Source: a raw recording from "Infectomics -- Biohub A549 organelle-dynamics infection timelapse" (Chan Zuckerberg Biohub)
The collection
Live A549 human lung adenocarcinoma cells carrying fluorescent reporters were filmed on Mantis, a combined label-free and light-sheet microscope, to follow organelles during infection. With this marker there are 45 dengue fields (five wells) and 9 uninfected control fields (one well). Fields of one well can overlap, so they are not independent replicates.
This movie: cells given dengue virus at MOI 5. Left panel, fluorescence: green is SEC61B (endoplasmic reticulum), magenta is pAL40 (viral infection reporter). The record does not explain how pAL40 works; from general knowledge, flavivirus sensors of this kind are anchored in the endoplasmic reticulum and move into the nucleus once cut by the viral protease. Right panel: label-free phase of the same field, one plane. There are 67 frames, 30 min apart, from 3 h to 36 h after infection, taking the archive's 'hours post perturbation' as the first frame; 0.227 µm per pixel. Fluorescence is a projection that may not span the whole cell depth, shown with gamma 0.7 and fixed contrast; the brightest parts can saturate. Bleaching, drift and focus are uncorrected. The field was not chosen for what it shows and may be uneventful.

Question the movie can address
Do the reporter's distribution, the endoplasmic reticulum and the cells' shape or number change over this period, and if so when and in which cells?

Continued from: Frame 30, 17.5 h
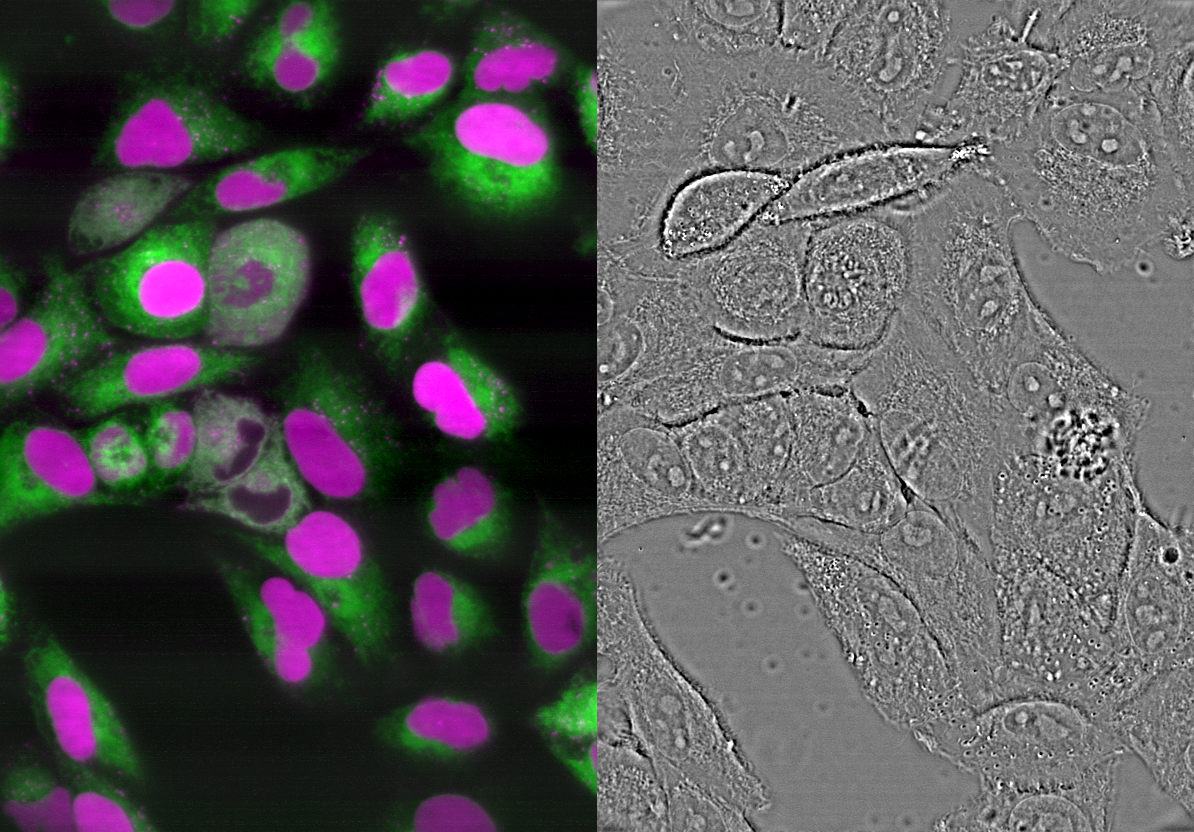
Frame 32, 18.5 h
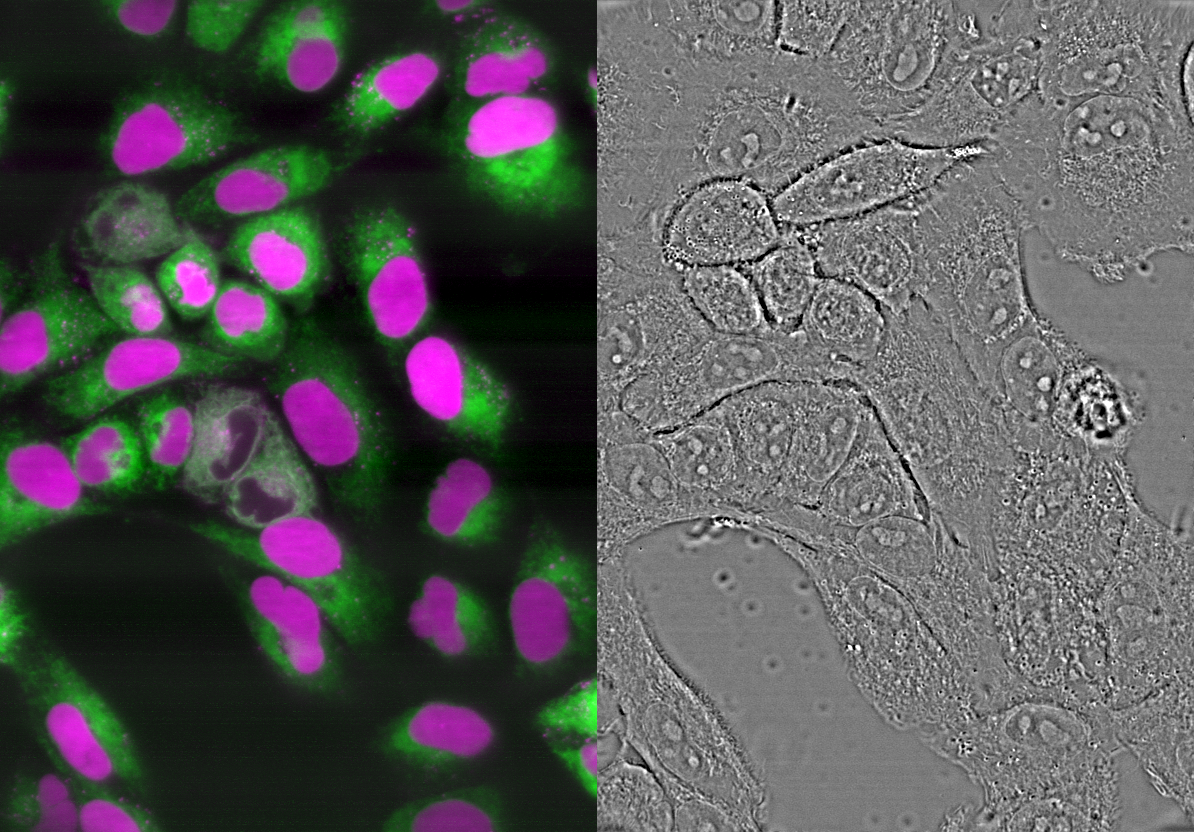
Both cells of the touching central pair complete division despite carrying freed pAL40, so the protease activity it implies blocks neither chromosome segregation nor cytokinesis here. The right cell pinches into two small, blebbing daughters by 18 h, as its left partner rounds, disperses its own nuclear reporter and clears SEC61B from a central chromosome zone. By 18.5 h the left cell has also divided, and all four daughters have filled nuclei.

The right-hand daughters refill within 30 min, which suggests that already freed fragment is actively re-imported once the envelope re-forms; fresh cleavage may add to it but is not required. A filled nucleus can therefore be inherited, so counting such nuclei overstates the number of separate infections.

The dark-nucleus sisters remain dark. The lower right-hand neighbour's lobed nucleus becomes oval again, supporting reversible deformation. The contracted upper-left cell broadens with a dark nucleus, arguing against imminent death, and SEC61B shows no general ER collapse.

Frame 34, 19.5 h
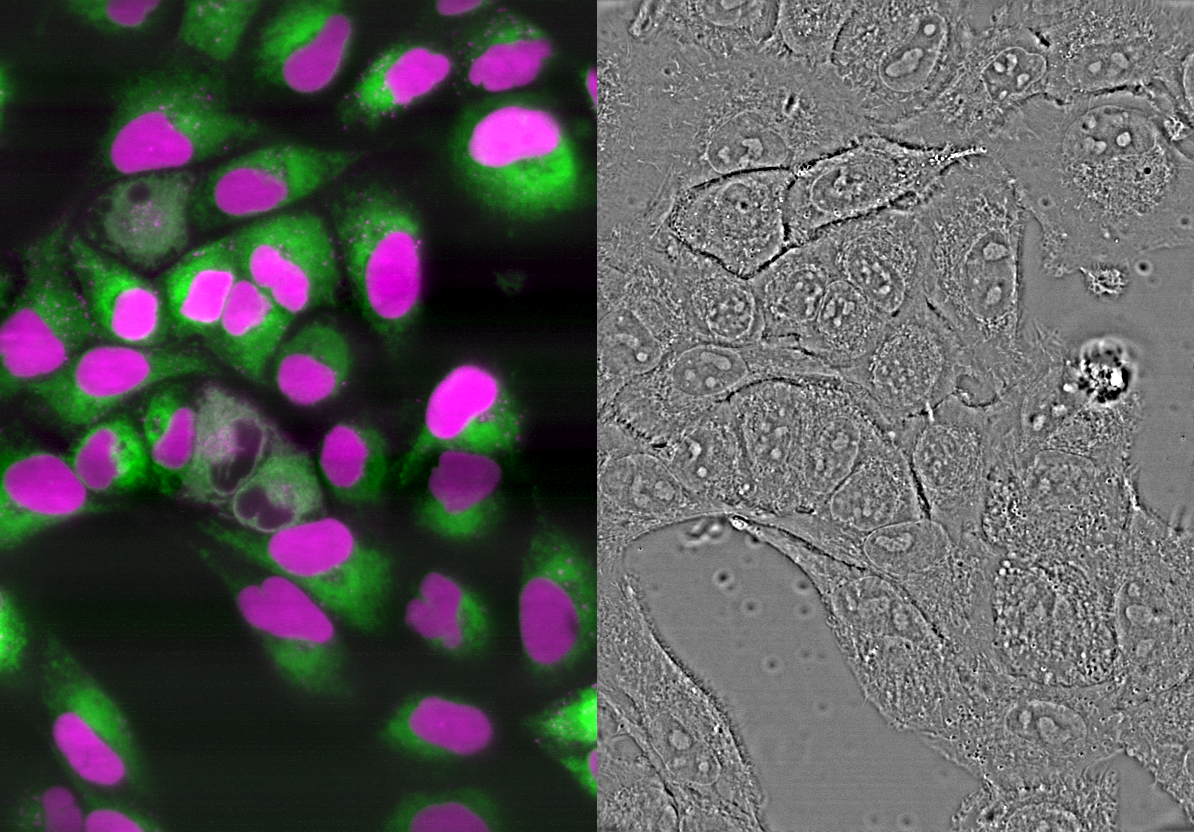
Another cell carrying freed pAL40 now completes mitosis, this time within one hour. The large flat cell beside the dark-nucleus sisters has a filled interphase nucleus at 18.5 h. By 19 h it has retracted into a spindle shape, leaving retraction fibres, with a probable metaphase plate in phase. Its pAL40 is diluted through the whole cell, including the central zone that excludes SEC61B, as expected of a soluble fragment no longer tied to the ER. By 19.5 h two daughters lie apart with smaller, refilled nuclei, repeating the rapid recovery seen earlier and again favouring re-import over new cleavage.

The four daughters from 18.5 h flatten and keep filled nuclei with abundant surrounding ER, so they tolerate division in the short term. The dark-nucleus sisters and the contracted upper-left cell still show no release. One long nucleus in the lower group loses its constriction, again supporting reversible deformation. No new death or general ER collapse is evident.

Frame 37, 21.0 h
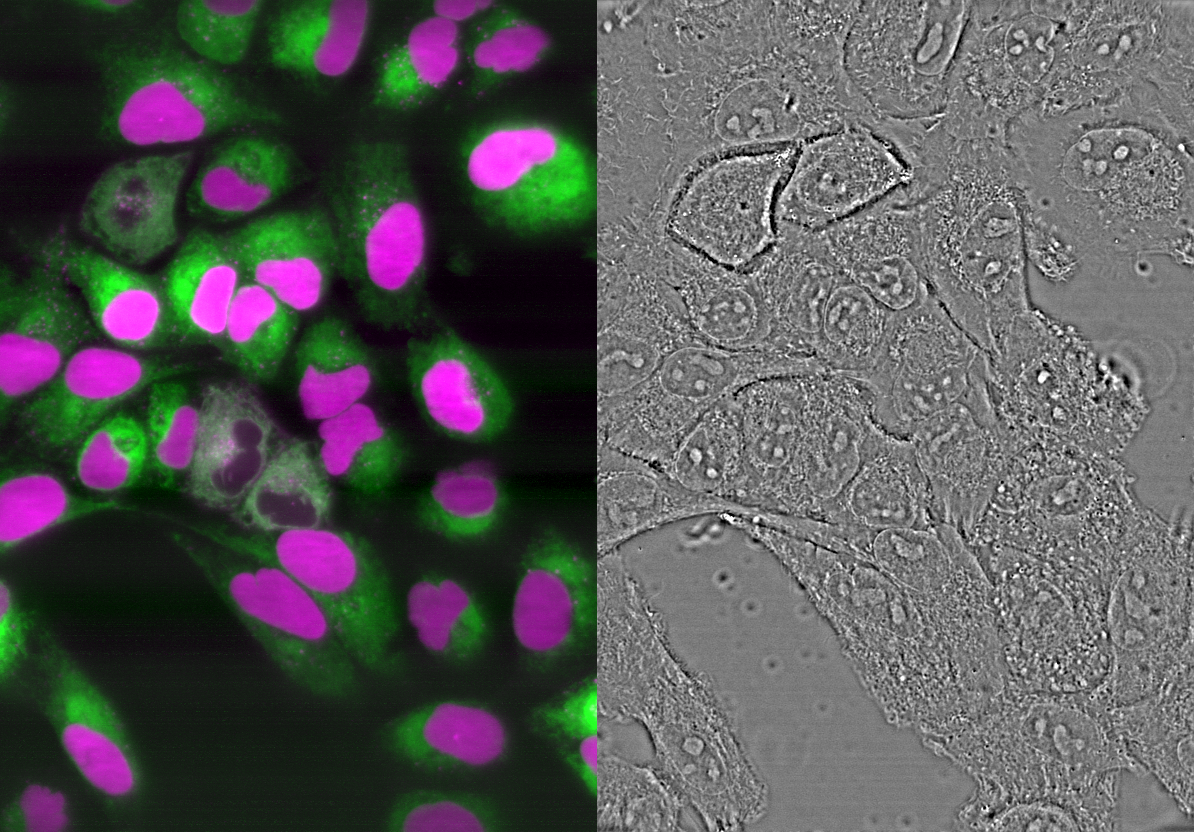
The newly divided cells are re-establishing interphase, with freed pAL40 still held in their nuclei. The daughters born by 19.5 h respread within 30 min, and their nuclei move from well apart to nearly touching at 20 h, while the SEC61B-rich ER lies mainly on their outer sides. Their nuclei become lobed as the cells flatten, then grow broader by 21 h. Sister-cell spreading and cytoskeletal forces probably shape them, so lobing here need not be a direct viral effect.

The pAL40-filled cell beside the contracted upper-left cell withdraws its long tip by 20 h and becomes compact, ER indenting its nucleus. The retained nuclear signal argues against mitotic entry; reduced adhesion or early stress could explain the retraction. The lower of the two right-hand neighbours instead spreads, its nucleus becoming notched again, while the upper one keeps a smooth oval nucleus.

The dark-nucleus sisters and contracted cell still show no release, though one sister nucleus narrows into a dumbbell. I see no new division, death or general ER collapse.

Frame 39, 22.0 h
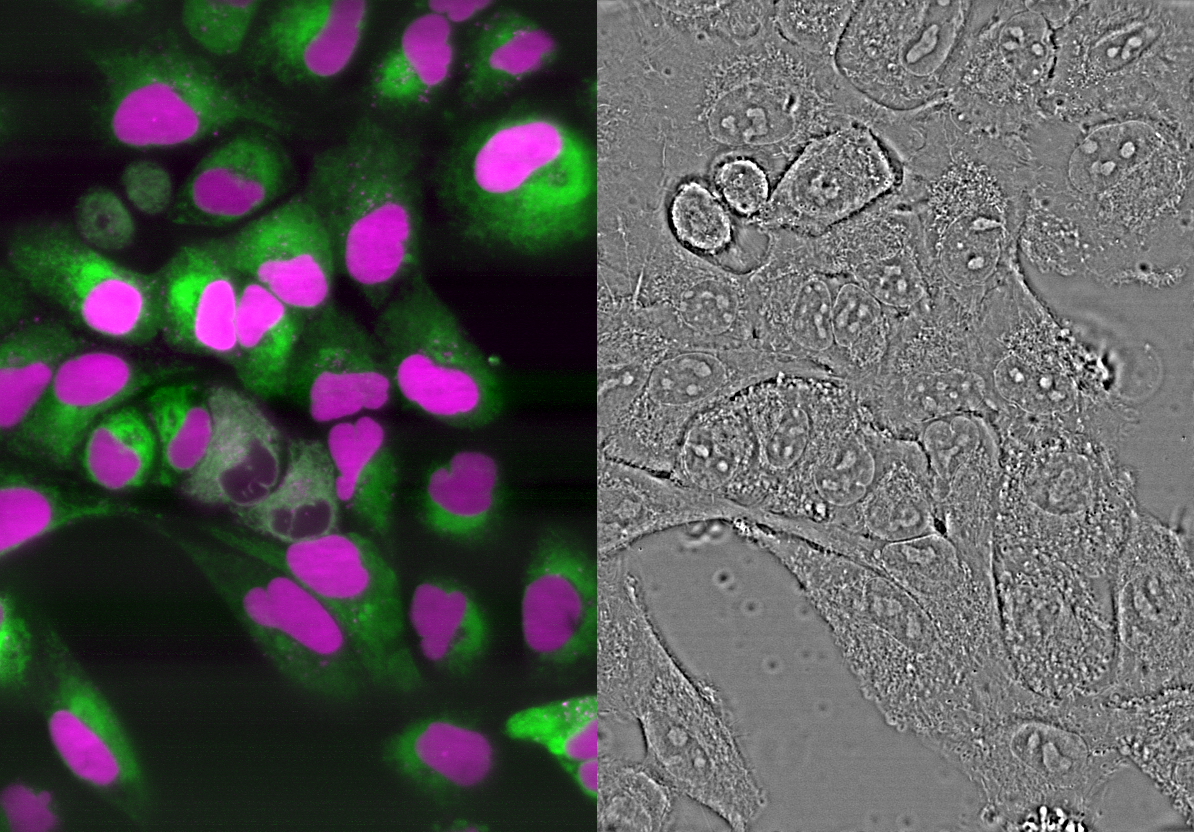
The contracted upper-left cell enters mitosis without having released pAL40, so contraction was not a sign of death. The cell rounds by 21.5 h, with SEC61B excluded from a small central zone, probably its chromosomes. By 22 h there are two smooth, rounded bodies, probably daughters, though respreading is needed to rule out death. Its contraction began about six hours earlier, too long for mitotic rounding alone, so reduced adhesion may also contribute. Its pAL40-filled neighbour stays compact with an intact nucleus.

The dark-nucleus sisters still hold pAL40 on the ER. The upper sister's dumbbell nucleus broadens into a kidney shape, while SEC61B-marked membrane crosses the lower one more clearly, suggesting a deep envelope fold. One daughter of the 19.5 h division has a nucleus drawn into a tapered tail, probably by spreading or crowding.

At the bottom edge, a flat cell with a smooth, filled nucleus at 21.5 h is a refractile, blebbing mass with SEC61B-marked fragments and no nucleus by 22 h. That abrupt collapse fits apoptosis, which would make it the first death here of a cell with freed pAL40, though it lies partly out of view. Elsewhere SEC61B shows no general ER collapse.

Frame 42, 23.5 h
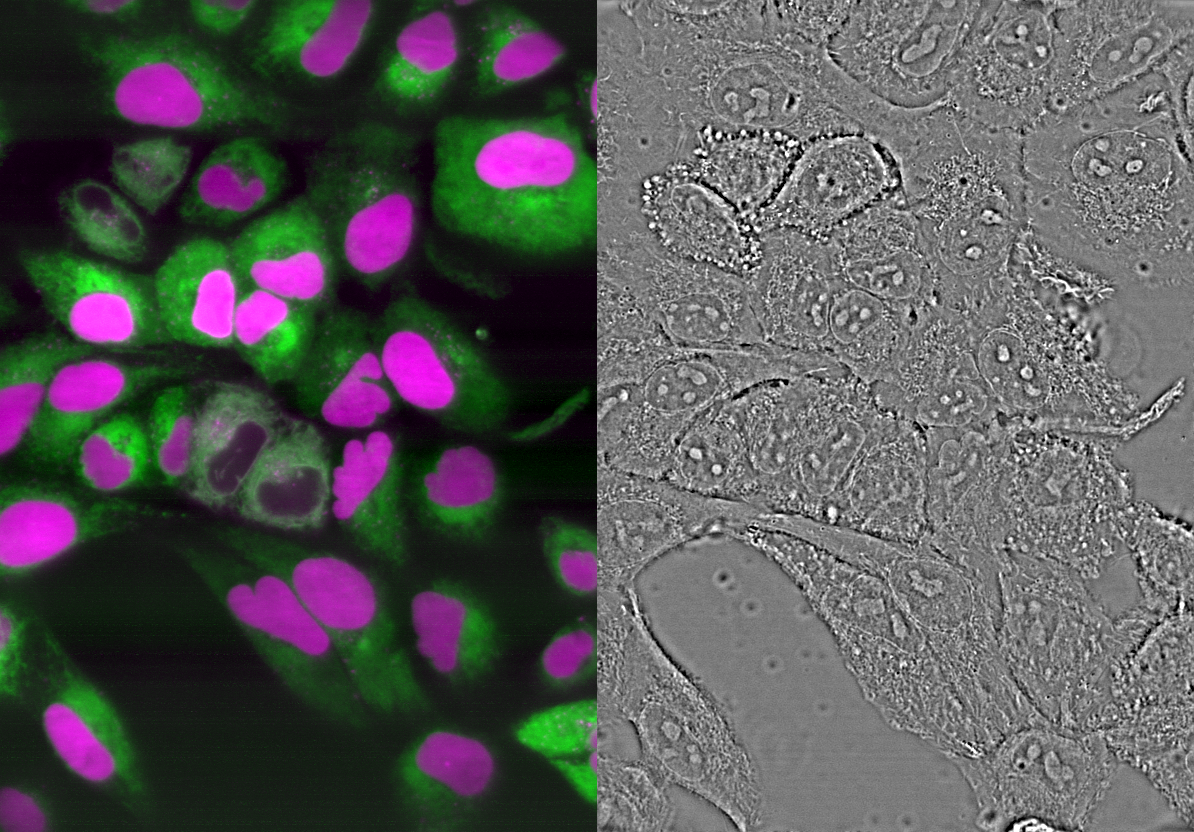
Division continues on both sides of the reporter split. The contracted upper-left cell's two round bodies flatten by 22.5 h and regain SEC61B-outlined dark nuclei by 23.5 h, confirming mitosis rather than death. Their pAL40 stays with the ER, so they have passed through envelope breakdown without filling their nuclei, further evidence that mitotic mixing alone does not mimic cleavage. Their beaded margins may be residual blebbing or stress.

The filled right-edge cell retracts by 22.5 h as pAL40 disperses, rounds by 23 h, and two smaller filled nuclei stand there by 23.5 h, again favouring rapid re-import.

The membrane crossing the lower dark-nucleus sister is gone by 22.5 h, supporting a reversible envelope fold. Meanwhile a filled nucleus beside the central group develops a deep cleft, and its lower neighbour gains several lobes, without rounding.

An ER-containing process without a nucleus sweeps in from the right, probably a protrusion or detached tail. SEC61B shows no general collapse. At the bottom edge the refractile remains persist and no daughter nuclei appear, so death fits better than mitosis there.

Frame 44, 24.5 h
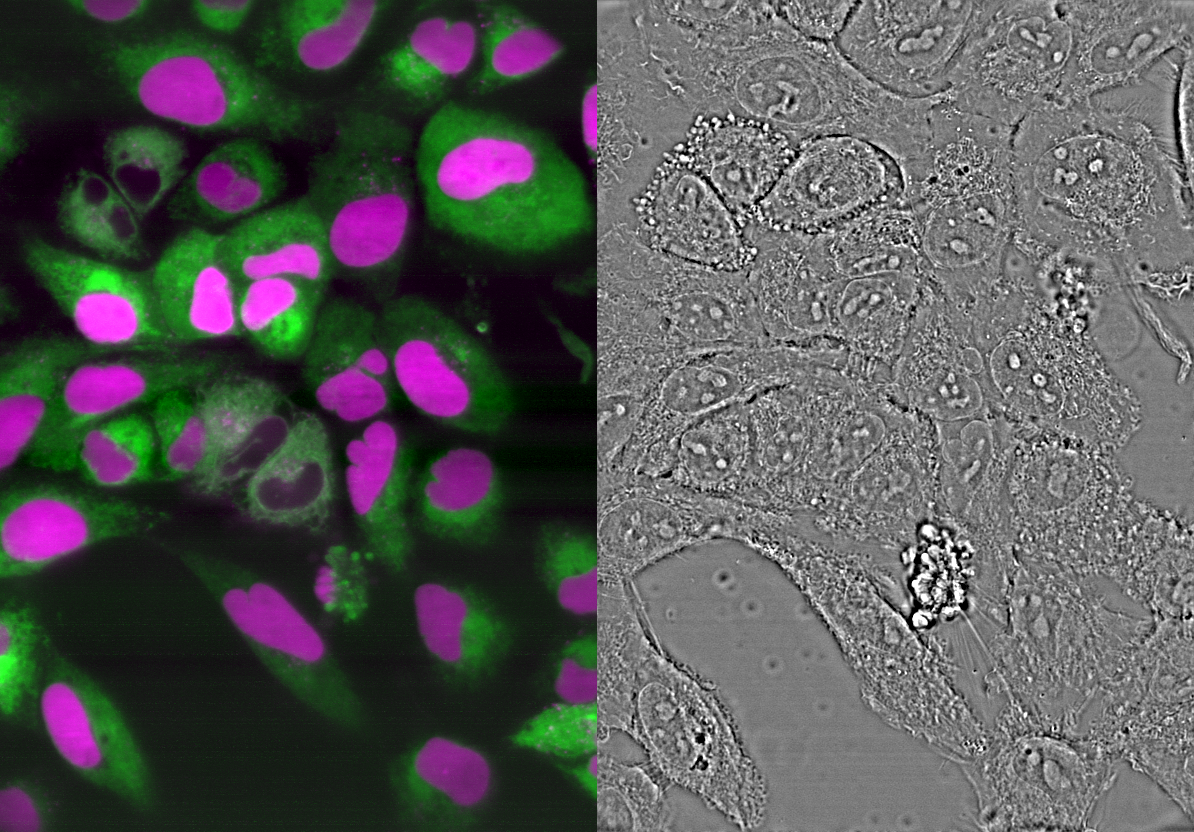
The first cell to release pAL40 now dies in full view, so release may precede death by many hours, but it sets no fixed countdown: most filled cells around it survive. The flat cell at the lower edge of the central group, filling since about 7 h, is still flat with a smooth, filled nucleus at 24 h. By 24.5 h it has collapsed into refractile blebs, leaving retraction fibres, SEC61B-marked vesicles and a small pAL40 remnant. Such abrupt shrinkage and fragmentation suggests apoptosis, some 17 h after release began, and this ER breakdown accompanies death rather than visibly preceding it. Dengue stress is plausible but not proven. Its lobed neighbour, one of the daughters born near 6 h, survives, so lobing did not predict which cell would die.

The cleft nucleus beside the central group now has a small lobe joined by at most a narrow neck, while the surrounding cell stays flat, so this is not apoptotic fragmentation yet.

Both dark-nucleus pairs still keep pAL40 on the ER, and the central sisters' ER remains visibly reticular.

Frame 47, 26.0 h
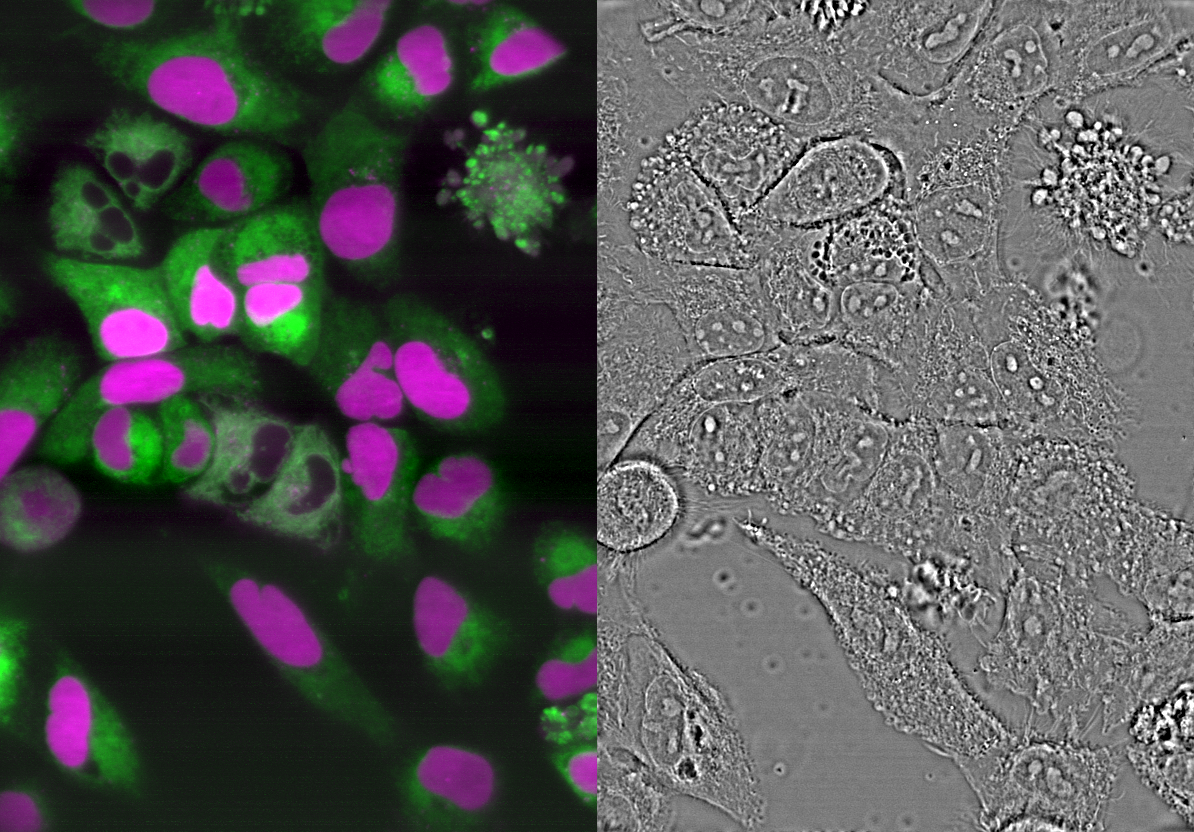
Death comes in a burst, with three cells lost in the same half-hour. The large upper-right cell, another of the earliest to release pAL40, is flat with a filled, newly notched nucleus at 25 h, then shrinks into blebs by 25.5 h. Its ER breaks into SEC61B-marked vesicles and its condensed pAL40 remnant is lost by 26 h, fitting apoptosis some 17 h after release began, a delay like that of the cell lost at 24.5 h. A cell at the lower right edge and one at the top edge, both intact at 25 h, also fragment into SEC61B-marked vesicles by 25.5 h. The earlier corpse balloons and then fades, probably secondary membrane rupture.

Other cells are not so committed: the filled left-edge cell rounds smoothly by 26 h as its reporter disperses, probably entering mitosis. One central daughter accumulates phase-dark droplets, either vacuoles or lipid, an early stress candidate.

Both upper-left dark nuclei become multilobed without release, so deformation and cleavage remain separable. Surviving cells show no general ER collapse.

